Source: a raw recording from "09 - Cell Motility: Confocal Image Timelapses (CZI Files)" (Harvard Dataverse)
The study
Live cells carrying a constitutive red reporter were imaged hourly in hydrogels (3D culture is inferred). Species, cell type and gel composition are not stated. The conditions are Control, Stiff and CondMed, inferred to mean untreated, gel stiffening and conditioned medium, each with three gels and three fields per gel, in four sessions.

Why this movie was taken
It is one of many fields collected to track cell motility; it was not chosen for an event. This is Stiff, gel 3, field 3: 10 frames, 1 h apart, labelled hours 15-24. What hour 0 marks, and the timing and dose of stiffening, are unknown. Left (grey): red reporter, maximum projection of 27 confocal planes (nominal step 5.67 µm), so depth is lost. Right: the same signal in red over brightfield, middle plane only, used by the authors to track gel drift. Each panel is the same 639 µm field, about 1.07 µm/pixel. The bright parts saturate. Drift is uncorrected: motion shared by the whole field is gel or stage drift, and cells may brighten or fade by moving in or out of the imaged depth. Lack of red does not mean lack of reporter. Large round outlines in brightfield are unidentified.

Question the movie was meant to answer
Do cells in this gel move or change shape over 9 h, relative to the gel itself, and how much?

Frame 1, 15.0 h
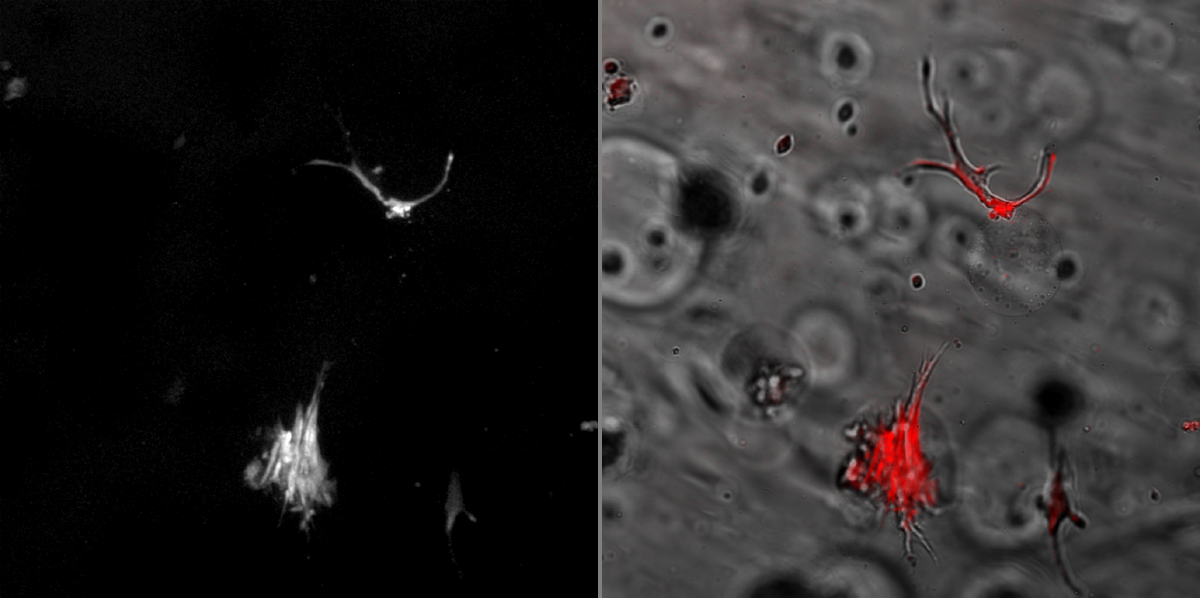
Cells carrying a constitutive red reporter are living inside a hydrogel, probably embedded in three dimensions. The reporter fills out their shape but says nothing about their signalling state. In other 3D gels, mesenchymal-type cells push out protrusions by actin assembly, grip the matrix through adhesions, and pull with actomyosin. To move their bodies they must also squeeze through the mesh, deform it or degrade it. In one synthetic 3D gel, stiffer matrix slowed the clearing of space for spreading yet gave larger final spread areas [PMC9036035], so this field asks whether cells still travel or reshape relative to the gel.

At 15 h the cells have already spread into the gel rather than staying round. The upper cell sends long, curved, branching arms from a small, bright, knobbly body beside a large round outline; one arm is clear in brightfield but only faintly reporter-positive, either because it holds little cytoplasm or because it lies at the edge of the imaged depth. Below it, a mass about 180 µm long combines parallel strands with rounded lobes, more likely several aligned cells than one, though projection and saturation hide the boundaries. A dimmer spindle-shaped cell lies nearby with thin processes at both ends. Small, compact bodies elsewhere may be unspread cells or debris. These shapes imply earlier protrusion, but one frame cannot show whether it continues.

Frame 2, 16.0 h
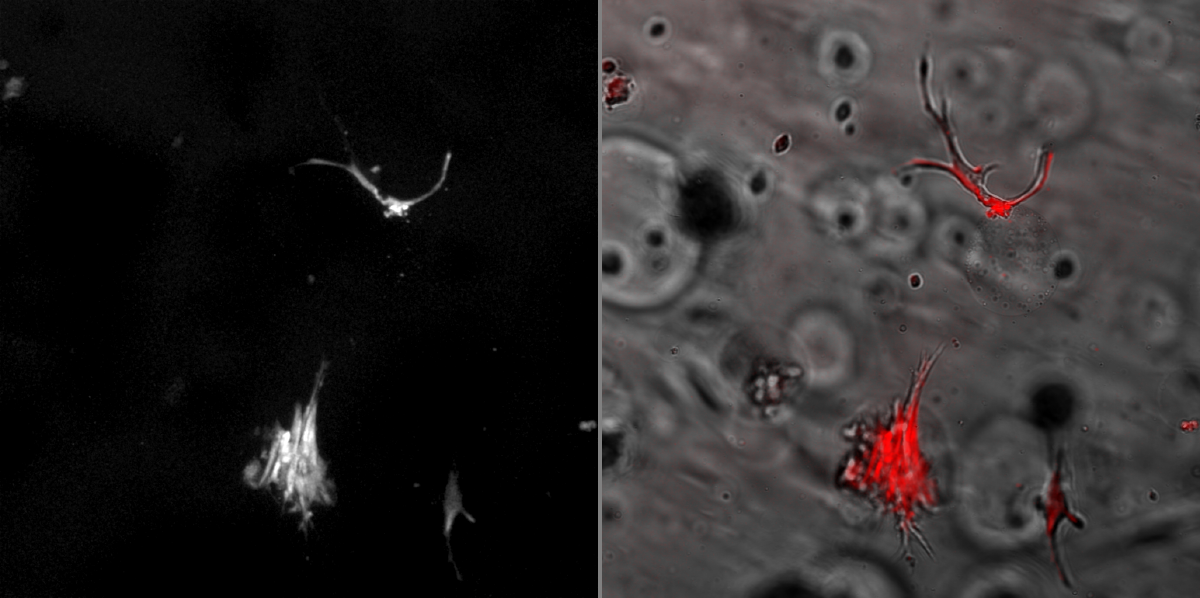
The cells hold both their positions and their shapes over this hour. The upper cell, the lower mass and the spindle cell all shift about 2 µm the same way as the small bodies and round outlines around them, so this is gel or stage drift, not migration. The curved arms of the upper cell keep their branch points and tips, and the lower mass keeps its long upper strands and forked lower processes, with no clear extension or retraction.

The reporter brightens slightly in nearly every cell and in most small passive bodies, and fields of control gel brighten in the same hour, so this shared rise comes from the imaging rather than from expression. The spindle cell gains more: its body brightens clearly and its lower process shows as a continuous line, while the brightfield outline does not lengthen. A slight change in imaged depth probably adds to the shared rise there, and growth does not.

The long processes are therefore stable over an hour, probably held by adhesion or confined by the gel. Balanced protrusion and retraction, or actin turnover inside a fixed outline, would look the same at this sampling.

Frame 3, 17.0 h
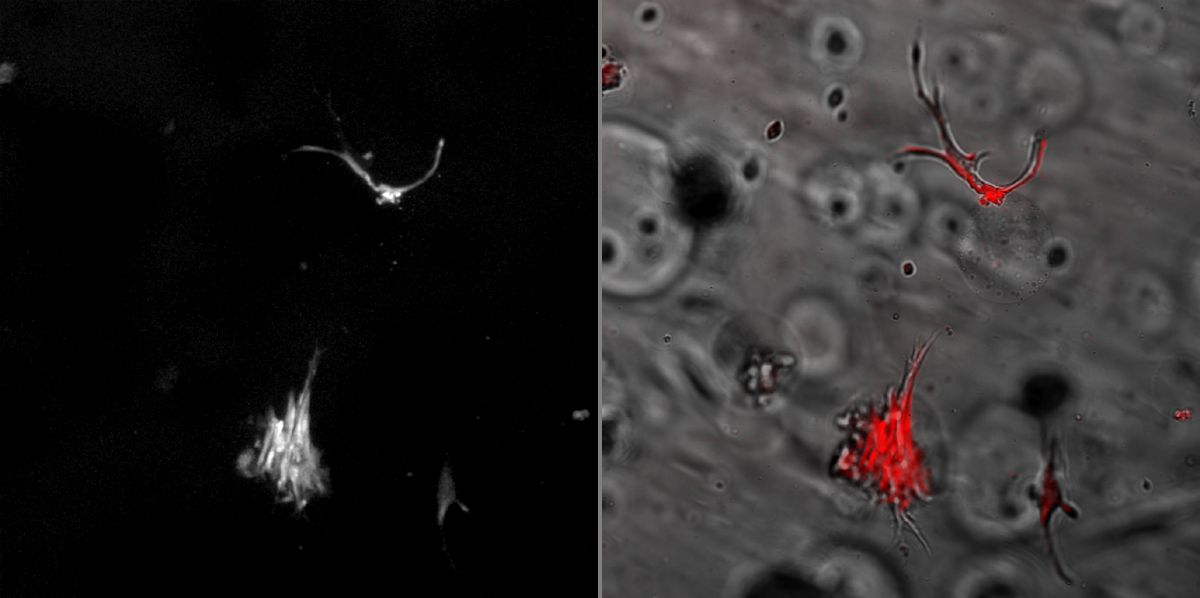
The cells stay anchored in the gel while the field drifts further. The upper cell, the lower mass and the spindle cell are all carried about 13 to 16 µm the same way as the round outlines and small bodies, a larger step than in the previous hour. Against those neighbours, no cell body moves by more than a few micrometres, too little to call migration.

Shapes also hold: the upper cell keeps its three-armed form, and the lower mass keeps its parallel strands, side lobe and lower prongs. The tip of its tallest strand shows a small fork of reporter, but brightfield had this tip split into two prongs from 15 h, and neither prong is clearly longer now, so the fork is not a new protrusion.

The spindle cell's lower process fades in the projection while its outline remains, so the earlier brightening there was probably a depth effect, not growth. Two hours of stability fit firmly gripped or confined processes, though unseen contractile force remains possible.

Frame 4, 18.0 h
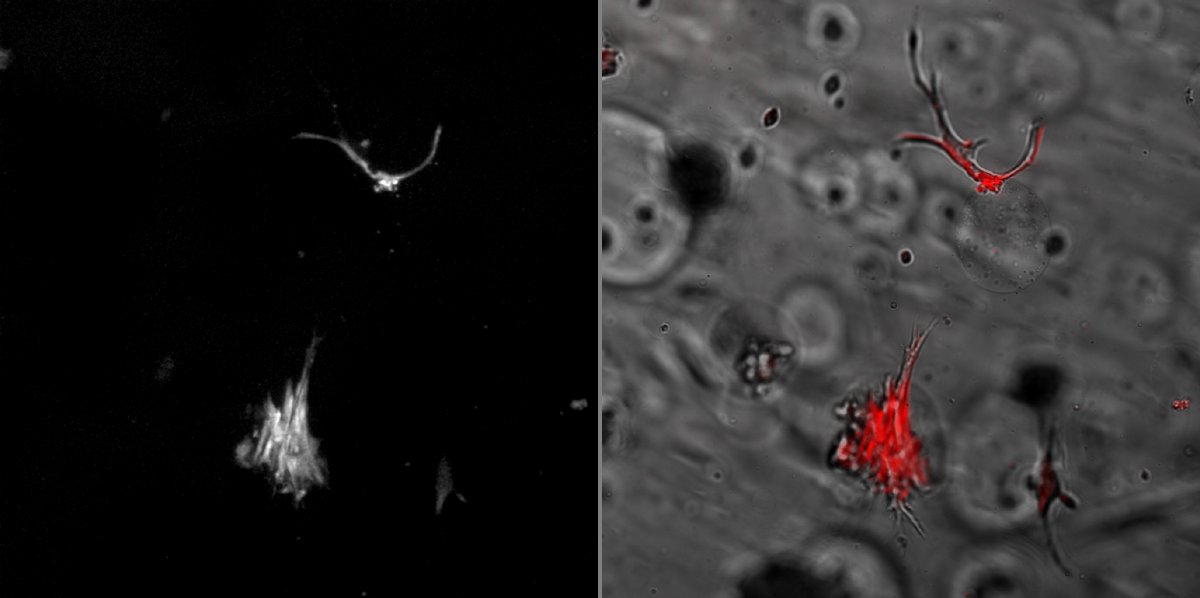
The cells remain anchored: for a third hour, none migrates relative to the gel. The upper cell, the lower mass and the spindle cell are carried about 10 to 14 µm in the direction of the earlier drift, together with the small bodies and round outlines. Neighbours near the spindle cell shift less than those near the upper cell, so the gel around the cells has lengthened by roughly 1% along the drift since 15 h; mild gel stretching explains this more simply than cells pulling at separate places.

The upper cell keeps its branching pattern, and the mass keeps its side lobe and forked tallest strand. One lateral arm of the upper cell now ends roughly 10 µm short in the projection, but its brightfield outline keeps its full reach, so its faint tip has lost visible reporter rather than retracted. The mass's long oblique lower prong ends about 8 µm shorter in brightfield than an hour ago. A filopodium-like tip could have withdrawn that far, though neighbouring processes also change contrast, so focus could be responsible.

The spindle cell's reporter dims and its lower process nearly disappears from the projection, yet brightfield still shows the process. Passive bodies, the other cells and cells in control gel dim too, so part of the loss comes from the imaging; the spindle cell's greater loss probably adds a depth shift.

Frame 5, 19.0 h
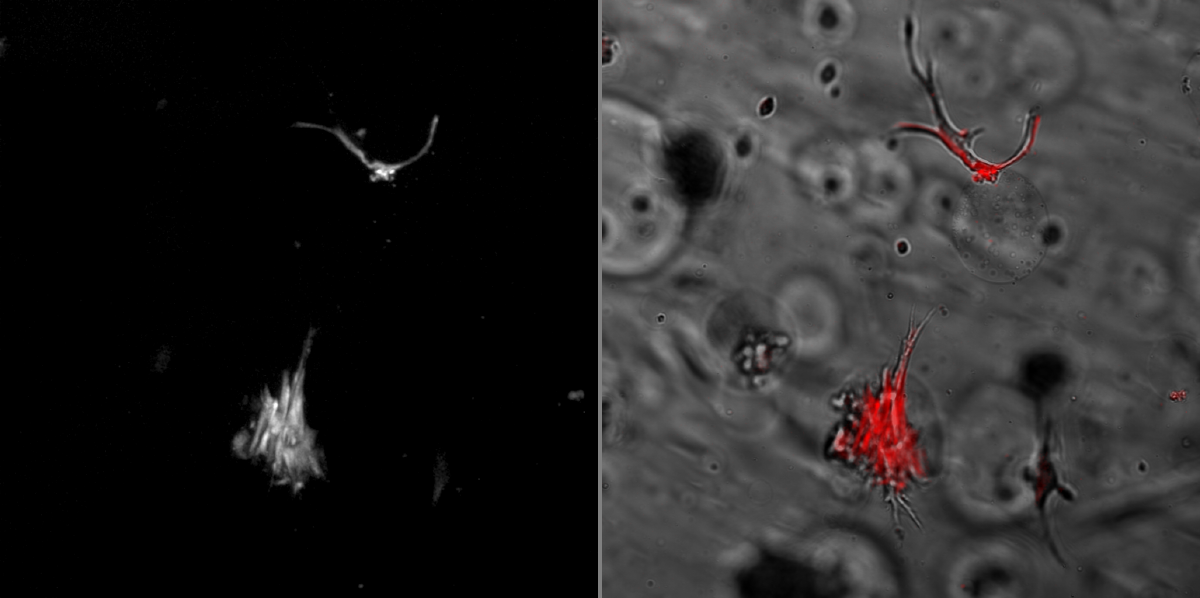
The cells stay anchored for a fourth hour. The upper cell, the lower mass and the spindle cell move about 9 to 12 µm with the small bodies and round outlines around them, leaving no clear migration against the gel.

The upper cell's lateral arm keeps its brightfield reach, so no sustained withdrawal is under way. In brightfield, the fine second prong on the mass's tallest strand is sharper and can be followed roughly 10 µm further than at 18 h. A filopodium-like extension could do this, but the neighbouring prong also gains contrast in the same hour and a pair of passive beads beside it blurs. A focus change is therefore likelier, and the main tip does not advance.

The spindle cell's reporter fades again while its body and both processes remain in brightfield, so it has not visibly rounded up or withdrawn them. Other cells, passive bodies and cells in control gel dim as well, but this cell loses much more, which a depth shift fits better than cytoplasmic loss. The granular, weakly reporter-positive cluster inside a round outline also stays compact, without sending out processes; whether it is alive is unclear.

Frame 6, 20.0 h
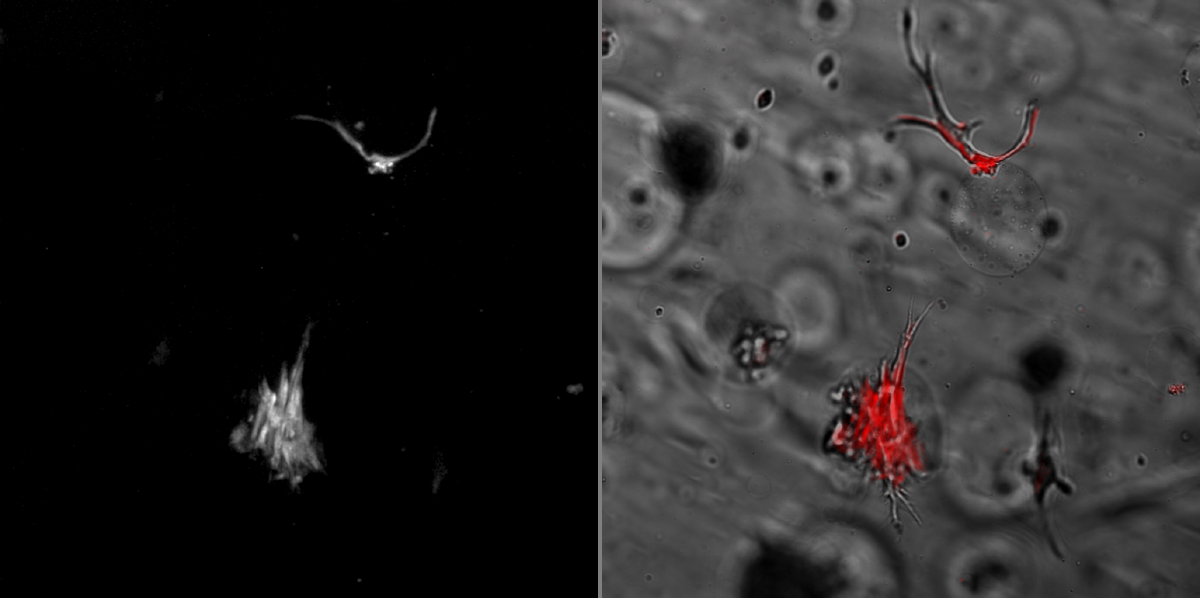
The cells stay anchored for a fifth hour. The upper cell, the lower mass and the spindle cell move only about 6 to 8 µm, in step with the small bodies and round outlines, so the drift is slowing and no migration is visible against the gel.

The upper cell keeps all three arms at the same brightfield lengths and curvature, including the lateral arm that seemed shorter in the projection at 18 h. The mass keeps its lower prongs and forked strand. The fork's second prong gains no more than about a micrometre, within measuring error, so the longer outline seen at 19 h is kept but not followed by steady extension. No cell body follows it either.

The spindle cell's reporter is now barely visible, yet its body and both processes persist in brightfield. The other cells and passive bodies are also dim in this hour, but none has lost as large a share of its signal. Dimming without rounding or withdrawal still argues against a collapsing cell, though it does not establish the cell's health.

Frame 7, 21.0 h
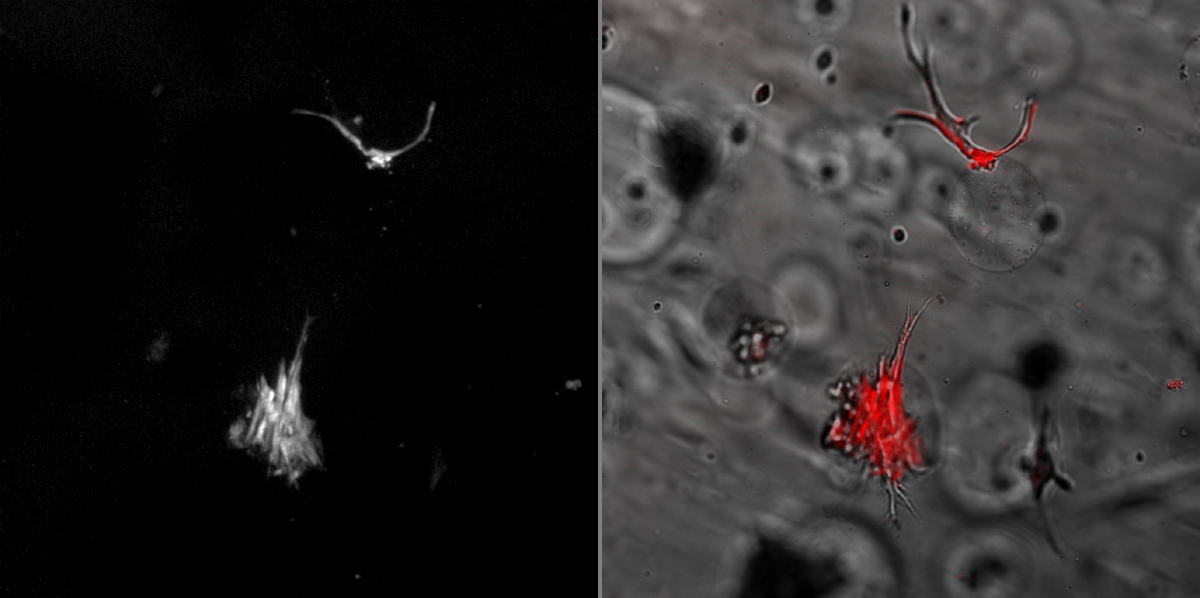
The cells remain anchored for a sixth hour. The upper cell, the lower mass and the spindle cell shift only about 4 to 7 µm with the small bodies and round outlines, leaving no migration against the gel.

The upper cell keeps its arms and the mass its parallel strands and lower prongs. One prong at the tip of the mass's tallest strand reaches several micrometres further in the projection, but only back to where its reporter could be seen at 16-18 h, and its brightfield outline moves only with the gel. It became more visible rather than grew.

The reporter looks brighter in nearly every cell. Passive bodies and the background grain rise too, and cells in control gel brighten in the same hour, so a change in acquisition explains this better than new expression. That the signal recovers also argues against bleaching as the cause of the earlier dimming. The spindle cell does not share the recovery and remains faint, with its body and processes in place; its lower process looks paler in brightfield, probably from a focus shift. Firm adhesion or confinement still fits this persistence, without distinguishing between them.

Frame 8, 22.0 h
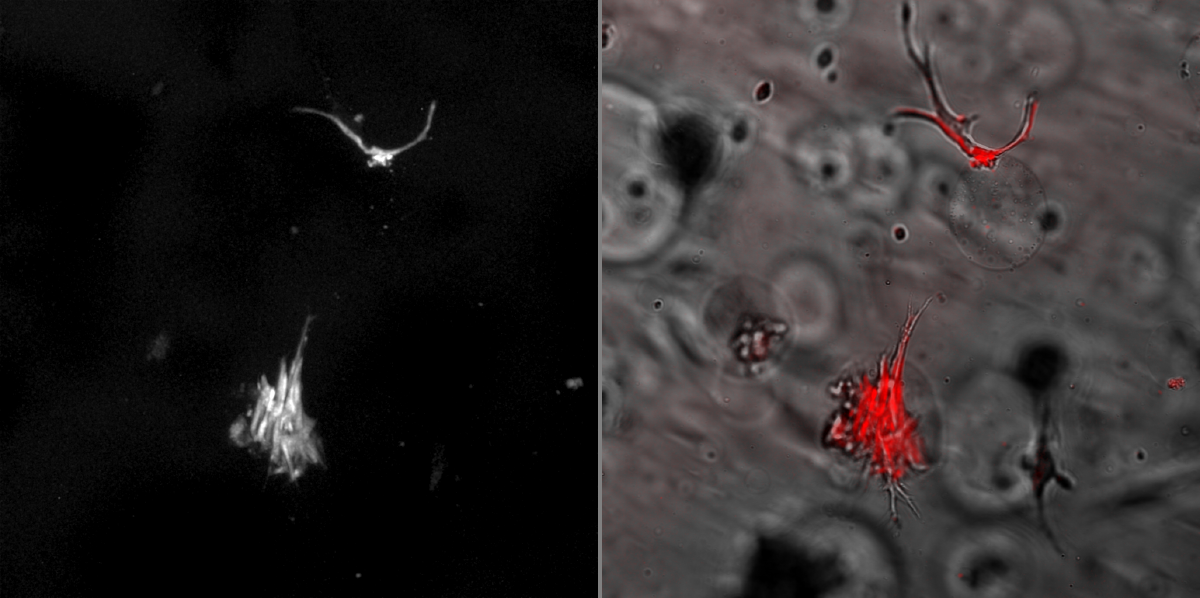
The cells remain anchored for a seventh hour. The gel has almost stopped drifting: small bodies and round outlines shift by only about 1 to 2 µm, and the upper cell, the lower mass and the spindle cell are equally still. If the cells had been crawling under their own power, some motion should have remained once the drift subsided, so this supports reading the earlier movement as passive transport.

The upper cell keeps the curvature and reach of its arms, and the mass keeps its strands, side lobe and lower prongs. The fine prong at the tip of the tallest strand gains no length, again arguing against slow extension there. The spindle cell keeps its body and processes despite very weak reporter. The background signal rises unevenly across the field, so brighter patches should not be read as new reporter expression. Adhesion or confinement probably still holds these shapes, though actin could be turning over inside them unseen.

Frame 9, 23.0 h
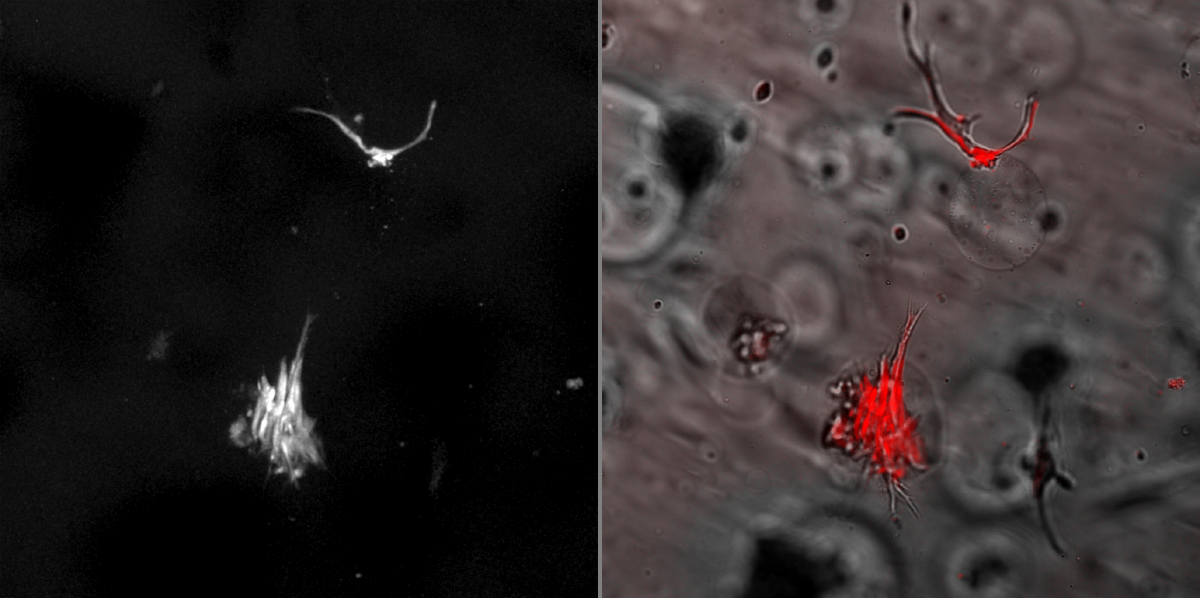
The cells stay anchored for an eighth hour, while one fine process of the lower mass may be changing at its tip. The small bodies, round outlines and all three main cells or groups barely shift, so little drift needs discounting and no migration is visible.

In brightfield, the longer prong of the mass's tallest strand ends roughly 8 to 10 µm short of its earlier reach. Local loss of grip or actin disassembly could retract such a tip without moving the body. The shortening is confined to this prong: the finer prong beside it and the mass's lower processes keep their reach, and passive beads just beyond the tip look no more blurred than an hour ago. A field-wide focus change is therefore a weak explanation, although the tip could have tilted out of focus. The projection cannot decide, because this part of the prong carried no visible reporter beforehand.

The upper cell's arms are unchanged. The spindle cell's lower process has darkened again in brightfield without lengthening. The mass's broad strands and side lobe also hold, so any remodelling is confined to one thin end, and the next hour must show whether it persists.

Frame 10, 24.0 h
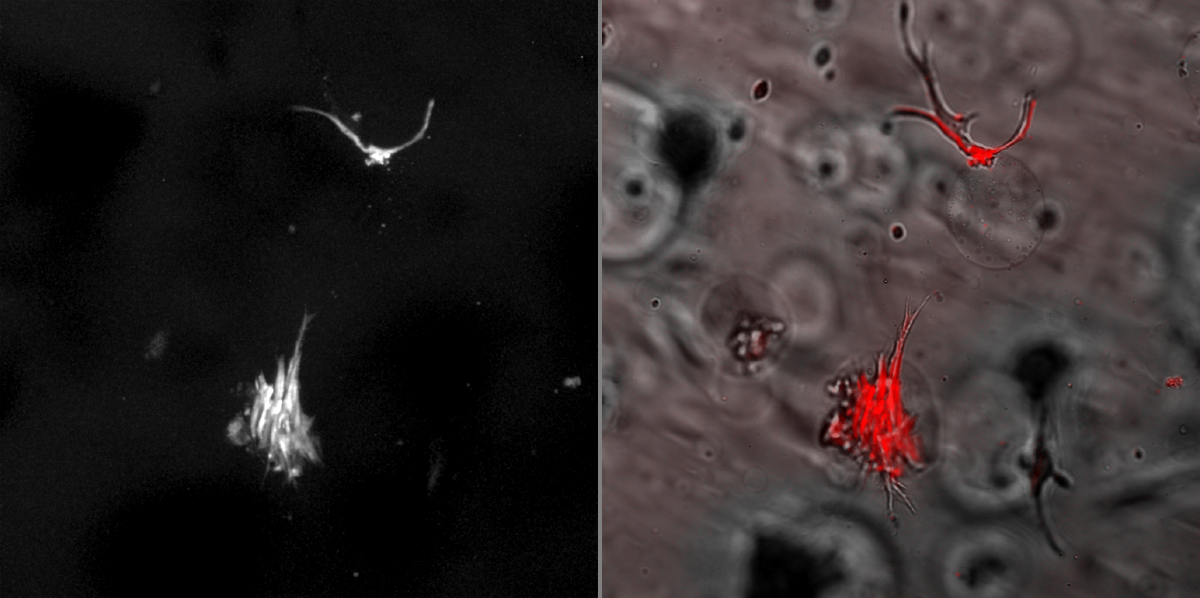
The cells remain anchored through the ninth hour, and the shortening at 23 h does not continue. The small bodies, round outlines and main cells shift together by about 2 to 3 µm. In brightfield, the shortened prong of the mass's tallest strand reaches roughly 8 to 10 µm further relative to the gel, back to its earlier end, while its neighbouring prong and the central lower process hold their length. A fine tip could retract and regrow by actin turnover, and a change limited to one prong beside steadily focused beads suits that better than a field-wide focus change. A tip that bent briefly out of focus would look the same.

The upper cell's arms and the spindle cell's processes hold their form. Over these 9 h, the cells were carried tens of micrometres with the gel, but none visibly migrated through it, and any reshaping stayed within about 10 µm at thin tips. Adhesion or confinement could explain this, as could low contractile or protrusive activity. Cells in two control-gel fields stay equally in place over the same hours, so nothing here assigns the stillness to stiffening.

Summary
The cells occupy a hydrogel as already extended, branched or spindle forms, with a constitutive reporter marking their cytoplasm. In other 3D gels, cells like these advance by coupling actin-driven protrusion to adhesion and contraction, then squeezing through or remodelling the matrix. Here that cycle produces no visible travel. From 15 to 20 h, the upper cell, the lower mass and the spindle cell are carried along with nearby small bodies and round outlines, fastest around 16-19 h. As the drift fades at 21-24 h, the cells become still too. The gel probably moves itself: it lengthens about 2% along the drift, and another field of the same gel moves the opposite way. The upper cell keeps its arms, and the mass keeps its strands, side lobe and lower prongs. An arm that seems shorter at 18 h keeps its brightfield reach. One thin prong of the mass shortens by 8-10 µm at 23 h and is back by 24 h, the best candidate for live tip movement, though a tip tilting out of focus is possible. Firm adhesion, confinement, weak motor activity or poor cell health could each explain the stability. Hourly sampling would miss brief protrusions.

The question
Largely answered for this field. The cells do not visibly move through the gel. Between 15 and 24 h they shift roughly 45-60 µm, but their immediate neighbours shift by nearly the same amount, leaving only a few micrometres, no more than the gel's uneven deformation could produce. The 15, 17 and 20 h frames show this shared transport; 22 and 24 h show that cell motion ends with the drift. Major shapes hold throughout, and uncertain tip changes reach about 10 µm (18, 19, 23 and 24 h). Depth movement, fine remodelling and behaviour before 15 h remain unresolved. Cells in two control-gel fields also stay in place, within about 3 µm, so stillness is not peculiar to this stiff gel; a few fields cannot show whether stiffening has a smaller effect.

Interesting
1. The upper cell's body stays at the rim of one round outline, and the mass lies within another faint one (15-24 h). Cells beside or within round outlines also appear in another field of this gel and in a control field. Cells may settle at cavities, inclusions or locally altered gel. The association is visible, but overlap in depth is possible and its meaning is uncertain. Labelling the gel and imaging in 3D would test it.

2. The spindle cell fades to roughly a tenth of its starting reporter by 20 h and stays faint, yet keeps its processes. All cells and passive bodies dim until 20 h and brighten afterwards, and so do control fields, so that shared course is acquisition. The spindle cell's failure to recover is its own. The faint ends of the upper cell's arms also fail to recover while the granular cluster brightens, as expected if the gel is shifting through the imaged depth. In a conditioned-medium field, cells likewise stay clear in brightfield after losing their reporter. A depth shift is favoured with moderate confidence; reporter leakage remains possible, and a deeper stack with a viability dye would decide.

3. The upper cell's long arm is sharp in brightfield but nearly reporter-free throughout. It may lie outside the imaged depth, be cytoplasm-poor, or be a track or residue rather than living process. Confidence is moderate that the difference is real, low on its cause; a deeper stack with membrane and actin labels would distinguish these.

